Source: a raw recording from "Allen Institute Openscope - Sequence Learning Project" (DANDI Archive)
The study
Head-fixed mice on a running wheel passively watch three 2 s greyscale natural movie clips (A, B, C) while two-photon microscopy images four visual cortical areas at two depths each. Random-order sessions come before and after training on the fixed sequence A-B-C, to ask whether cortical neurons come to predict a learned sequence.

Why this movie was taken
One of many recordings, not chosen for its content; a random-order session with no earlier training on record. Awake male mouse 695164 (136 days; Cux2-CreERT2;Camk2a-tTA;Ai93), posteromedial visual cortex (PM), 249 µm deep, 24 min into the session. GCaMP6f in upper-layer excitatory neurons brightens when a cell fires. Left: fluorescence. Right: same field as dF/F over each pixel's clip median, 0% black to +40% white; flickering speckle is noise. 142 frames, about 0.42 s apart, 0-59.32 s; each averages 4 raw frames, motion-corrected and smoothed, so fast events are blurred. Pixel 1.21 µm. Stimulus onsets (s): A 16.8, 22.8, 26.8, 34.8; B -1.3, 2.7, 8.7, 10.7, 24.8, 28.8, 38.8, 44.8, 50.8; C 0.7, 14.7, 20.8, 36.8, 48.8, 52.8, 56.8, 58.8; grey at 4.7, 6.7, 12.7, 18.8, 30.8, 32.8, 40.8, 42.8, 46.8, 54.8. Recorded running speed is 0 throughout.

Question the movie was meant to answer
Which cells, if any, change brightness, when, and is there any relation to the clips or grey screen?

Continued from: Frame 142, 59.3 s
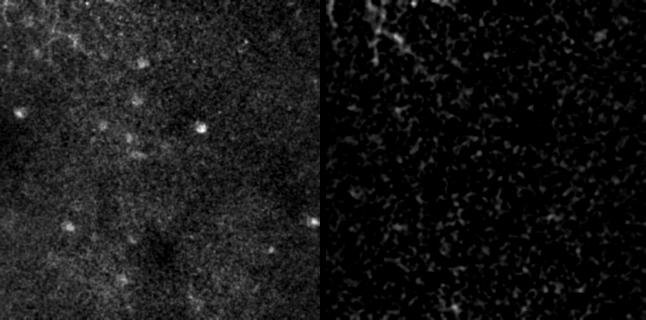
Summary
Excitatory upper-layer neurons in PM integrate visual and recurrent input. Spikes admit calcium, which brightens GCaMP6f in somata and, during strong bursts, in dendrites. Over the minute, firing was sparse and passed between small groups of cells while the mouse stood still. Some cells kept a loose relation to a clip. A soma beside the vessel-like shadow fired 0.6–0.9 s into C (1.3, 15.6, 21.5, 57.6 s). The topmost upper-left cluster soma fired in A (17.7, 27.8, 35.3 s) but also on grey (13.5, 55.5 s). The bright right-of-centre neuron burst early in B (8.8, 29.4 s), then repeatedly from about 38.7 s, across late C, B and grey, leaving a residue by 44.6 s, and again in C (53.4, 54.3 s). Other cells fired without a clip: one near the top at 7.6 s, two distant cells together at 32.4 s. A neuron probably beyond the top edge loaded its dendrites at 17.7, 23.6, 49.6 and 58.9 s.

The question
The movie shows clearly which cells brighten and when, and gives partial evidence of clip preference; no cell answered every repeat. The vessel-side soma fired in four of seven full C clips, missing 36.8, 48.8 and 52.8 s, with weak rises late in three B clips. The topmost cluster soma fired in three of four A clips. Such alignments would arise by chance in about 1.5% of time-shifted traces after allowing for all cells and clips tried, but the time windows were chosen after seeing the data. The bright right-of-centre neuron burst in three of the eight B clips that began here, weak evidence alone. In another recording of the same field eight days later, after training and with the mouse running, it fired in seven of twelve B clips, within about 1.1 s of onset, and no comparable event fell outside B. It is therefore probably B-preferring but unreliable and also internally driven. The A preference of the cluster soma was not seen there, and the vessel-side soma was silent in the only three C clips, so those two remain tentative. Sparse, well-timed but variable episodes are typical of movie responses in visual cortex (PMC8397750). Bottom-edge dendrites fired in A (23.6 s) and B (25.7, 29.4 s), so they did not choose a clip. Neuropil averaged about 1% higher early in clips than at the same phase of grey, mainly in B and C; visual neuropil responses are also known in V1 (PMC5519560). Yet its two largest rises, over 3%, came on grey (32.4, 42.5 s).

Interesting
1. The bright right-of-centre neuron stayed active for roughly five seconds across C, B and grey, with a dip at 42.9 s and recovery at 43.3 s. B may have boosted a self-sustained episode; persistent recurrent drive or intrinsic bursting could carry it on. Indicator-related hyperexcitability is possible but less likely: epileptiform events were found in one of seven Cux2;Camk2a-tTA;Ai93 mice and are brief, large and widespread (PMC5604087), unlike this single cell. I am confident of the long episode, unsure of its cause. Targeted patch recording, with synaptic blockers, would help.

2. Branches entering from the top edge lit up in the same pattern four times, early in two A clips and one C clip and at a C-to-C change, always with a corner process and a body cut by the edge. One neuron filled by back-propagating spikes is likely, but dendritic calcium spikes could look similar. Faster volumetric imaging of soma and dendrites, with sparse labelling, would test this.

3. Field-wide neuropil rises on grey, 1.3–2.4 s after B ended (32.4–33.2, 42.1–42.5 s), exceeded those at clip onsets. No sideways tissue shift accompanied them, but depth changes are not excluded. They could be delayed rebound, spontaneous network activity or arousal; confidence is low with two cases. Many offsets with pupil tracking and a calcium-insensitive reference would decide.

